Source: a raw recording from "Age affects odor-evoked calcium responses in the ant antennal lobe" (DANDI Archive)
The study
The authors image the antennal lobe of living clonal raider ants (Ooceraea biroi) during odour stimulation, asking whether odour coding differs between young, nurse-like workers (about two weeks) and older, forager-like workers (about two months). Ants received five general odorants, two alarm pheromones or paraffin oil solvent; odorants were at 3% or 48%.

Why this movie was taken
It is one recording of that collection, not selected for what it shows: a 60-day-old worker given 48% isopropanol, a general odorant. The same ant has another isopropanol recording. GCaMP6s (brighter when calcium rises) is in Orco-positive olfactory sensory axons in the glomeruli. Right antennal lobe, two-photon; up is lateral, right anterior, though the picture may be rotated or mirrored. Top row: mean of 4 planes 25-70 µm deep; bottom: 4 planes 85-130 µm; glomeruli outside these are missed. Left: fluorescence, contrast set separately per row. Right: dF/F against the first 3 volumes (dark grey none, brighter a rise, black a fall). 40 volumes, 1.21 s apart, 0-47.18 s; odour triggered 2.4-7.4 s. Pixel 0.385 µm. Planes are aligned in x and y only; depth shifts can give flicker or mottling, and bleaching slow dimming.

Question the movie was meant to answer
Does fluorescence in the antennal lobe change around the isopropanol stimulus, and if so where, when and for how long?

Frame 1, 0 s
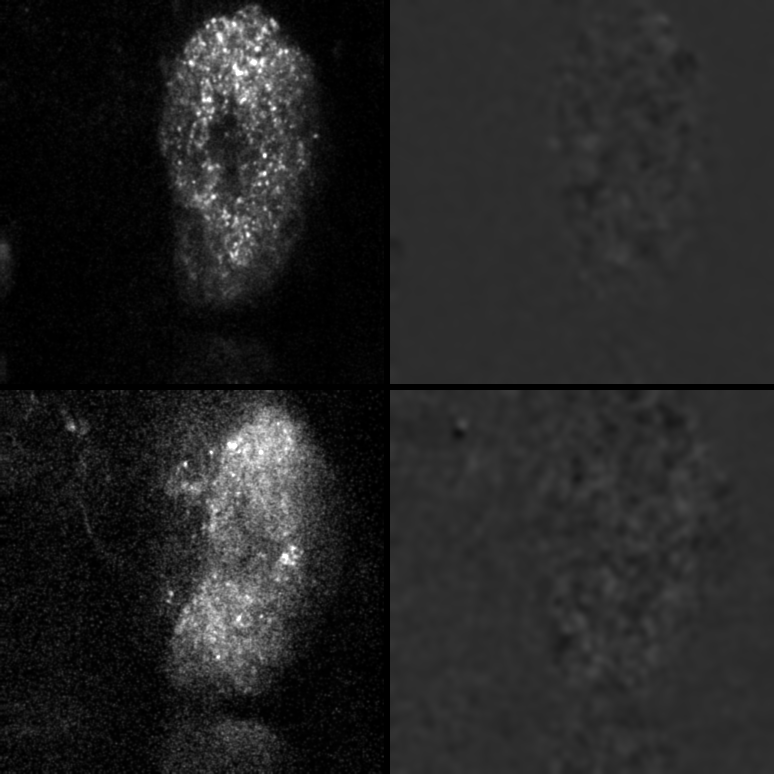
Olfactory sensory neurons in the ant's antenna send their axons into the antennal lobe, where axons sharing a receptor generally converge on one glomerulus and pass their signals to projection neurons and local interneurons. Odorant receptors work with the co-receptor Orco as ligand-gated cation channels, so a suitable odour depolarises the neuron, fires spikes and lets calcium into its axon terminals. GCaMP6s sits in these Orco-positive axons and therefore reports the lobe's sensory input, not its output. Clonal raider ants have about 500 glomeruli, and the experiment asks which of those in view a high dose of isopropanol recruits in this older worker, and for how long.

No odour has been triggered yet, and the axons are at rest. Resting GCaMP6s fluorescence fills the lobe: superficially it is densely punctate around a dim core, probably a region with few labelled terminals, while the deeper neuropil looks smoother. The puncta may be axonal varicosities or reporter aggregates, so brightness here does not by itself mean activity. The dF/F maps hold only faint mottling, with no glomerulus-sized rise. Because this volume is part of its own baseline, near-zero change is expected; the mottling sets the noise that a response must exceed.

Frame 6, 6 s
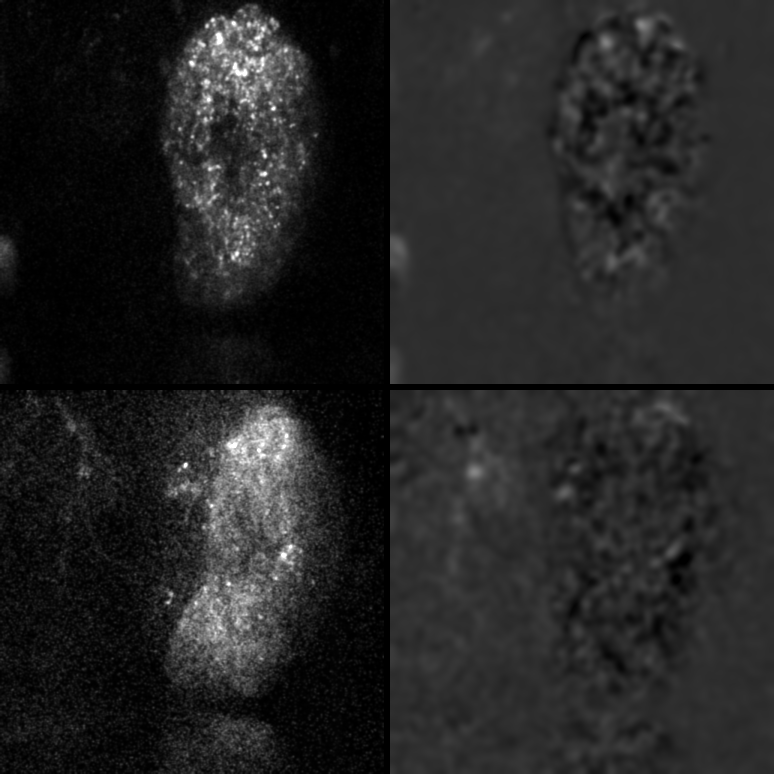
Isopropanol probably recruits one small group of sensory axons, at the lateral end of the superficial lobe. A compact spot about 8 by 7 µm brightens by roughly half at 5 s, about 2.4 s after the trigger, and a little more by 6 s. It rises before the rest of the lobe changes much, as calcium entering terminals that share a receptor should. Its size suggests one small glomerulus or part of one. Otherwise no glomerulus in view stands out.

Between 5 and 6 s the brain also shifts, probably in depth: fine-grained rises and falls break out side by side across the lobe, strongest superficially, and a fluorescent body at the posterior edge of the field enlarges. The labelled processes posterior to the deep lobe do something different. Their original curved branch stays in place and equally bright, while a swelling beside it more than doubles, a second branch appears and the surrounding tissue brightens diffusely, in both depth ranges. Rise without a matching fall suits calcium in neurites outside the lobe, though local movement could contribute. Odour, airflow or the ant's own arousal could drive it.

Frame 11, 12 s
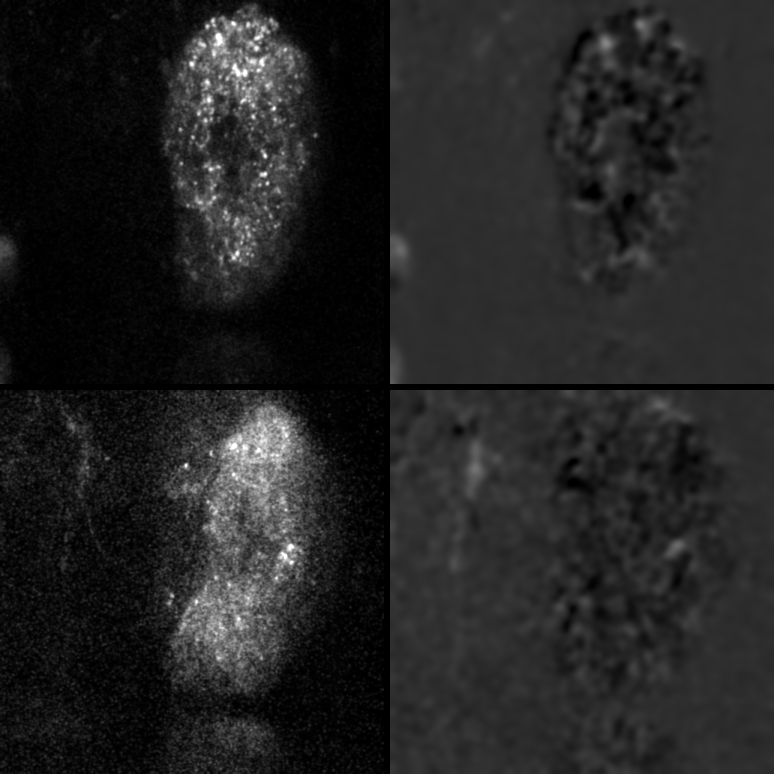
The lateral axons keep responding as the trigger ends at 7.4 s. Their spot peaks about 70% above rest near 8.5 s and is still about 50% up at 12 s, so calcium outlasts the odour pulse, or odour lingers at the antenna. In Drosophila too, receptor neuron axons show odour-evoked calcium changes that outlast the stimulus (PMC5960692). The same ant's other isopropanol recording brightens at the same place from about 5 s, peaks near 8.5 s and decays, although the rest of the two change patterns do not match; its ethylpyrazine recording lacks this early rise. That favours odour input over movement.

The brain meanwhile holds its displaced position: the superficial mottling of 6 s barely changes to 12 s and the body at the field's edge stays enlarged. The spot cluster on the deep lobe's anterior margin keeps a rise beside a fall, as displaced bright structures would, and the deep lateral rim stays weakly raised. Posterior to the lobe, the swelling and second branch stay about twice as bright or more, and the tissue around them remains raised, while the original branch is unmoved.

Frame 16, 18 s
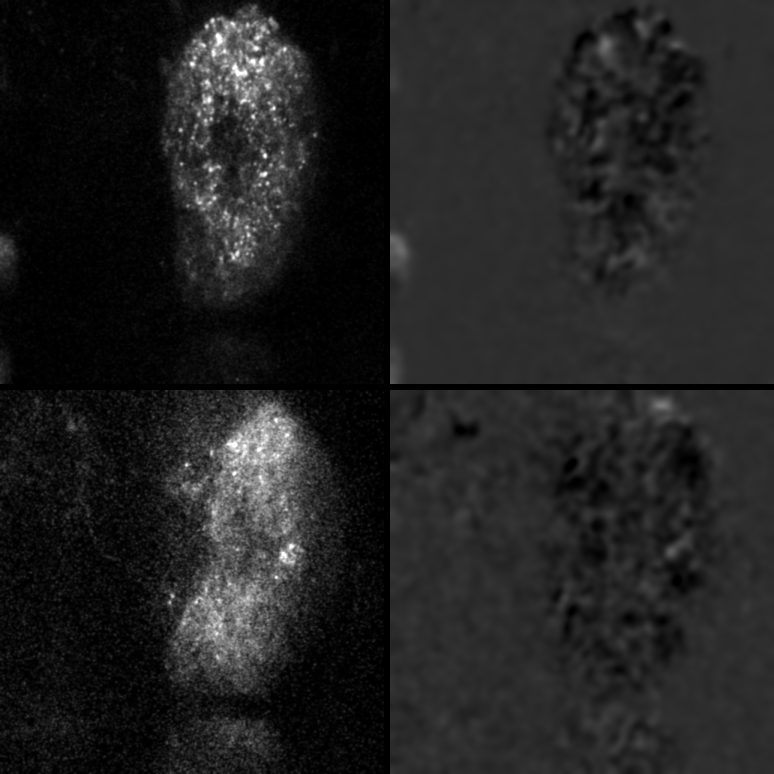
Calcium in the lateral axons is falling: their spot drops from about 40% above rest at 14-15 s to under 30% at 18 s, roughly half its peak, as a response to a past odour pulse should. GCaMP6s itself loses calcium at about 1-5 per second at 20 °C (PMC5138832), so a decline over many seconds must reflect slowly falling calcium or lingering input rather than the sensor.

The processes posterior to the lobe also return to rest. Their swelling, second branch and surrounding glow fade between 13 and 17 s, while the original curved branch remains traceable at 17-18 s. The lobe's displaced pattern hardly changes over the same seconds and the body at the field's edge stays enlarged, so the fade is not the brain moving back. It better fits a calcium transient in these neurites ending.

The deep lateral rim stays raised without fading, beside darker neuropil, which suits displaced tissue more than an odour response. The anterior cluster keeps its paired rise and fall. The lobe as a whole is about 6-7% dimmer than at the start, probably from bleaching and defocus; inhibition need not be invoked.

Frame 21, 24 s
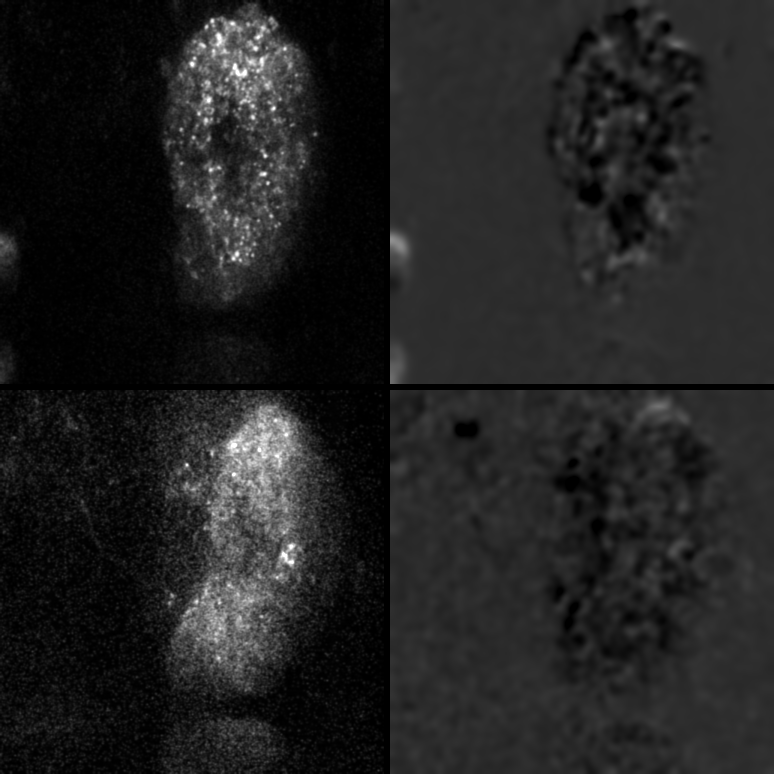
The lateral axons approach rest, their spot only about 10% above its starting level by 22-24 s, so the probable isopropanol response has lasted some 15 s or more. No other glomerulus in view brightens.

The brain largely holds still in its displaced position: the superficial pattern of rises and falls changes little from volume to volume between 19 and 24 s, with the slight deepening of falls expected from continued dimming. The processes posterior to the deep lobe are quiet, their swelling and second branch back near or below starting brightness. Their thin curved branch stays traceable, with clarity limited by its faint signal, and need not mean movement.

Only the deep lobe's lateral rim varies noticeably, weak at 19 s and 22 s, stronger at 23 s and an arc along the border at 24 s. Small wobbles of a bright edge explain that better than calcium in one glomerulus, and a volume every 1.21 s is too slow to reveal any pumping rhythm.

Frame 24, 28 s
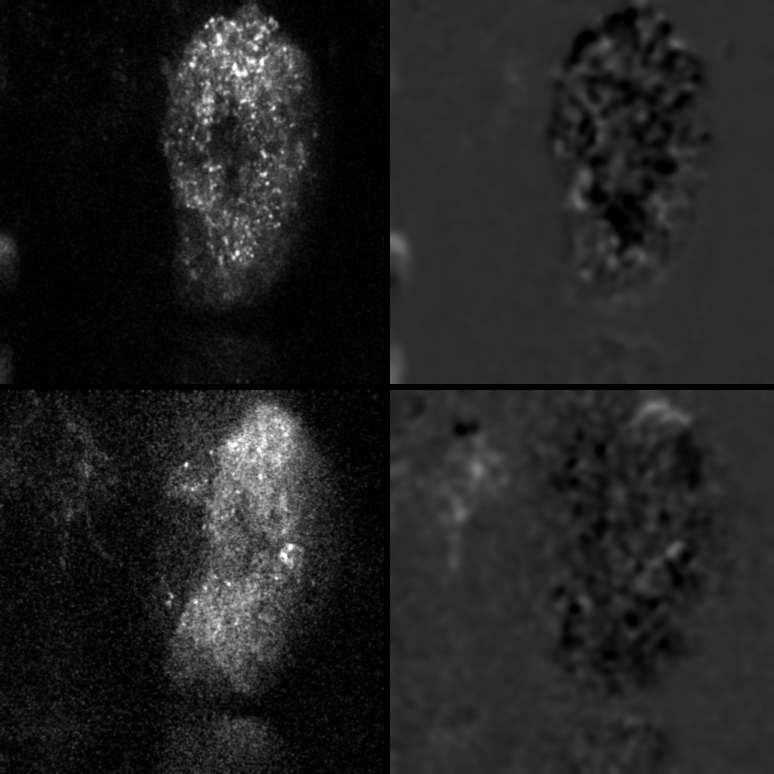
Some 20 s after the trigger ended, neurites posterior to the lobe and a patch of sensory axons within it brighten almost together. From 25 to 26 s both places are still near rest. A compact patch on the superficial posterior margin begins to rise at 27 s and is about a third above its preceding level at 28 s. At 28 s the swelling and second branch of the deep processes triple within one volume, at the same sites that brightened during the odour, again with a diffuse rise around them and their curved branch in place.

A new displacement does not explain this well: the fine texture of the rest of the superficial lobe stays almost unchanged, and no matching fall opens beside the posterior patch. Calcium in both places is more likely, spontaneous or linked to something the ant did, since no odour was triggered then. Local deformation cannot be excluded. The deep lateral rim's arc is clearer at 28 s, which may be an edge effect. The lateral spot that responded earlier stays near rest, so this is not a repeat of the isopropanol response.

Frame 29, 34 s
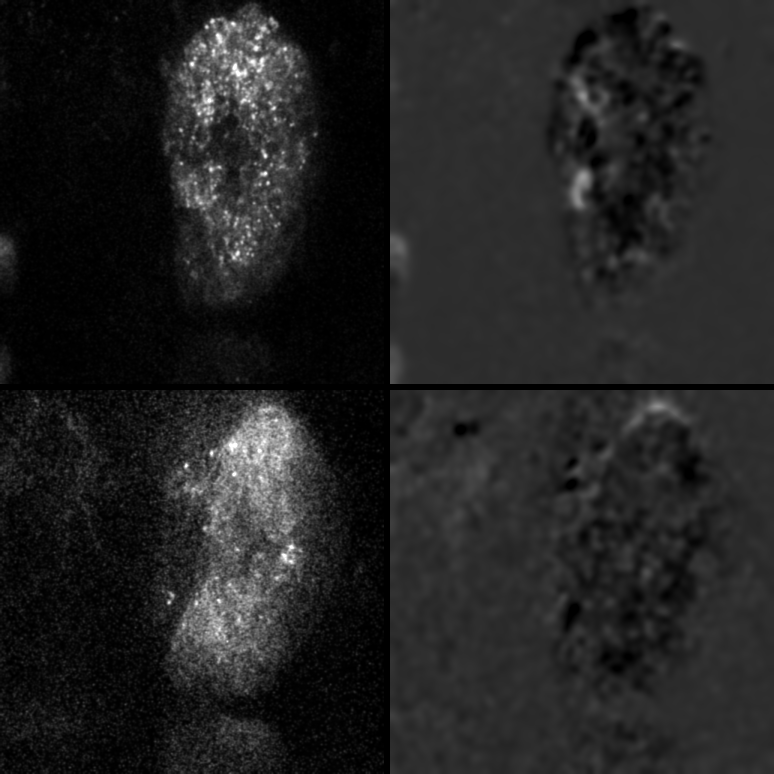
Sensory axons on the superficial posterior margin now probably carry sustained calcium. The compact patch, about 15 by 7 µm and glomerulus-like, climbs until about 30 s, some 60-70% above its level before 26 s, then holds to 34 s. A second patch lateral to it brightens from about 28-29 s and keeps growing. Neither has a comparable new fall beside it: the dark tissue between them was already dim before they rose, and elsewhere the superficial lobe keeps its texture. Activity of one or two glomeruli therefore explains them better than displaced terminals, although local deformation remains possible. Starting 20 s after the trigger ended, they are unlikely to be a direct isopropanol response.

The swelling and branches posterior to the deep lobe peak at 29 s, nearly three times their starting brightness, and lose most of that rise by 34 s. That fade is slower than GCaMP6s itself (PMC5138832), so calcium or input probably declined slowly. Because the neurites fade while the patches hold, the two signals are separate. In the deep lobe, the lateral arc persists and begins to extend along the posterior border.

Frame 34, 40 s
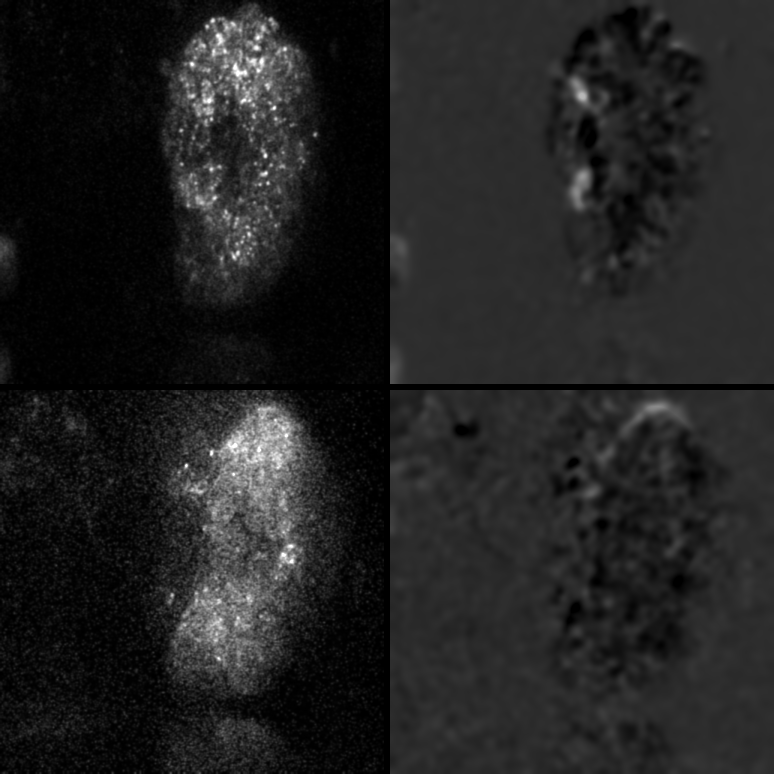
Two groups of sensory axons on the superficial posterior margin stay bright, nearly 33 s after the trigger ended. The more medial, compact patch has held its level for about 10 s, which implies sustained firing if it is calcium, since one brief burst would have decayed. The lateral patch is still brightening slowly, so the two follow different time courses; a single movement of the lobe should have changed both at once. The darker tissue between them is no dimmer than it was at 18-25 s and is not the other half of a displacement.

Posterior to the deep lobe, the swelling and its surroundings have returned to rest by about 36 s, while the original thin branch can still be followed. In the deep lobe, the lateral arc extends along the posterior border, with weak rises roughly beneath the two superficial patches. These could be out-of-focus light or deeper parts of the same axons, or a shifting edge. The anterior cluster's paired rise and fall stays weak and variable, as movement would produce.

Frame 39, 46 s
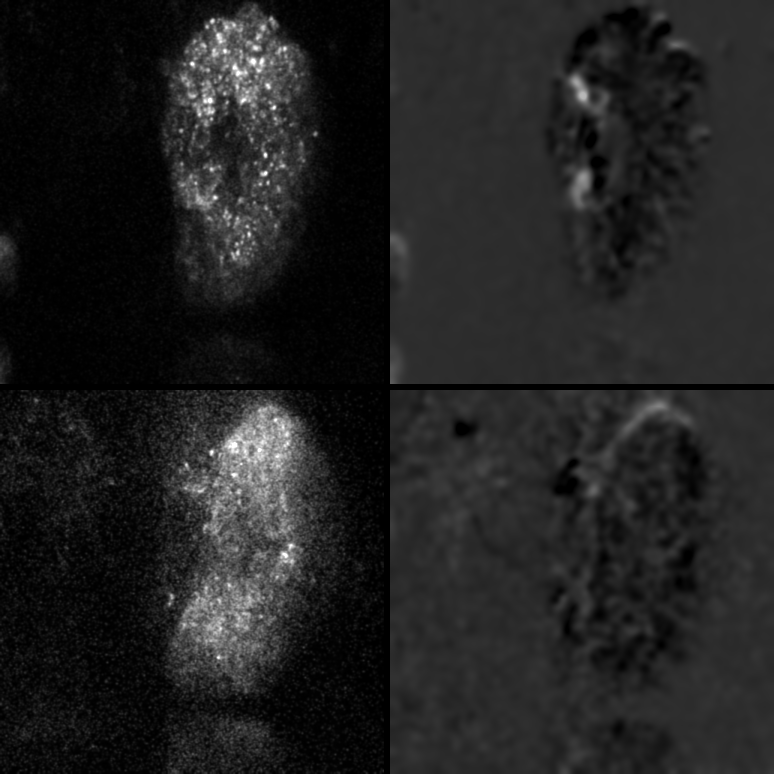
Both groups of axons on the superficial posterior margin remain bright, the compact one for about 16 s at a nearly steady level and the lateral one now levelling off. Sustained firing of a few glomeruli is the simplest reading, because no comparable fall lies beside them and the rest of the superficial lobe keeps its texture, though a slow local deformation could mimic it. They bear no clear timing relation to the isopropanol pulse.

Posterior to the deep lobe, the labelled processes are quiet until 45 s and brighten weakly at 46 s, at the same swelling and second branch as before. The diffuse rise around them is small. This is another rise with no odour trigger, so the neurites do not simply report isopropanol. In the deep lobe, the lateral arc persists and its stretch along the posterior border fluctuates, clearer at 41, 44 and 46 s than at 42 s, as an edge near focus would.

The lateral spot that brightened with the odour is now slightly below its starting level, in step with slow dimming, so its response has ended.

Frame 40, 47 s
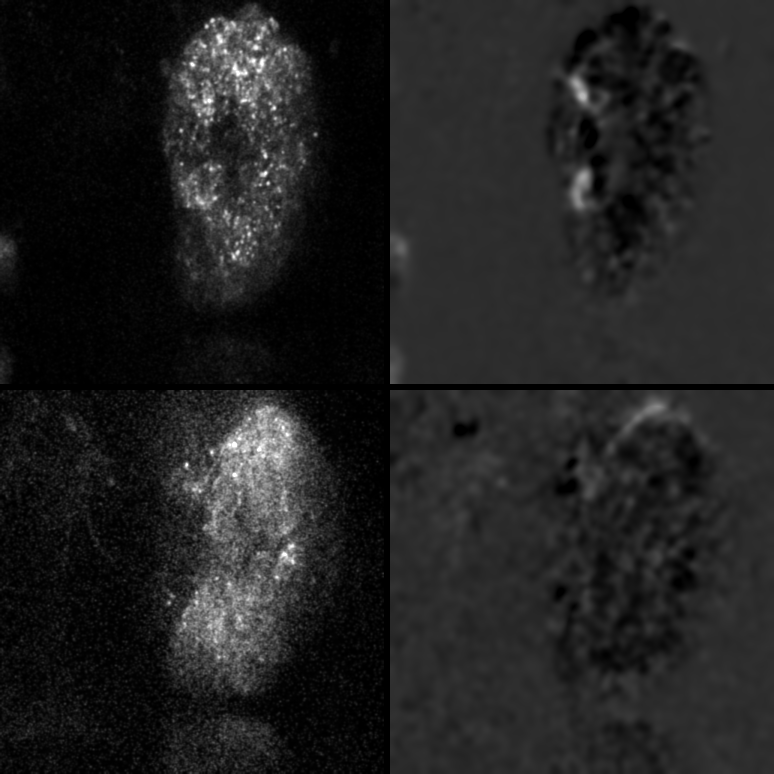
The sensory axons end the recording with the two superficial posterior patches still bright and the lateral, odour-locked spot back at or below its starting level. Outside the lobe, the processes posterior to it keep their weak rise of 46 s, and their original bright spot remains, dimmed to about 60%. The deep lateral arc keeps its crest, and the rises and falls on the deep posterior margin rearrange slightly, as shifting edges would.

Over the whole trial, isopropanol probably recruited one small set of Orco-positive axons at the lateral end of the superficial lobe, from about 5 s until roughly 20 s. Most mixed rises and falls date from a brain shift at 5-6 s that was not reversed, and two posterior glomeruli probably became active from about 27-29 s without odour. Other weak responses could be hidden by the shift, and glomeruli between or beyond these planes were missed. One trial cannot show an effect of age, and solvent trials are needed to separate odour from airflow.

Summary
Olfactory sensory neurons carry odour signals from the antenna to glomeruli, where spikes admit calcium into their terminals and GCaMP6s reports this input. At 0 s the Orco-positive axons are at rest, densely punctate superficially around a dim core and smoother in the deeper neuropil. At 5 s, during the isopropanol trigger (2.4-7.4 s), a compact spot about 8 µm across at the superficial lobe's lateral end brightens. It peaks about 70% up near 8.5 s and decays almost to rest by 22-24 s, probably an odour response. Between 5 and 6 s rises and falls also appear side by side across the lobe and persist, so the brain probably shifts in depth once and stays there. Labelled processes posterior to the lobe brighten from 5 s, fade by 17 s, brighten again at 28 s and fade by 36 s, with a weak rise at 46 s. Two compact patches on the superficial posterior margin rise from 27-29 s and last to 47 s without matching falls, which suits sustained activity of a few glomeruli better than displaced tissue.

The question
Yes, with caution. Within the lobe, one small site at the superficial lateral end rises from about 5 s, some 2.4 s after the trigger began, peaks near 8.5 s, halves by about 16-17 s and is near rest by 22-24 s. The same ant's other isopropanol recording rises at the same site and time, and its ethylpyrazine recording does not, so odour input is likely. The widespread mixed rises and falls from 6 s are mostly displacement. The stronger posterior rises start about 20 s after the trigger ended and are probably not direct responses to isopropanol. Motion could mask other weak responses, glomeruli outside these planes were missed, no solvent trial was compared, and one trial cannot address age.

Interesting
1. Neurites posterior to the lobe brighten with the odour and again at 28 s without it, while a neighbouring branch stays in place. The same ant's other isopropanol recording and two other old ants given isopropanol show a similar rise at 5-9 s. Calcium is likely; I do not know what the neurites are, or whether odour, airflow or arousal drives them. Filming the antennae and body during odour and solvent trials, and tracing the fibres in fixed brains, would test this.

2. Two superficial posterior patches stay bright for about 16 s or more without odour. Sustained spontaneous firing of one or two glomeruli is most likely, because the surrounding texture is unchanged and no comparable fall appears, but local deformation is possible. A calcium-independent reference fluorophore in the same axons would separate the two.

3. Resting fluorescence differs with depth: bright puncta surround a dim core superficially, while deeper neuropil looks smoother apart from a bright anterior cluster. I am sure of the pattern, less of its meaning, since scattering also blurs deep tissue. Puncta could be varicosities or reporter aggregates, perhaps accumulating with age. Synaptic and GCaMP immunostaining in young and old ants would help decide.

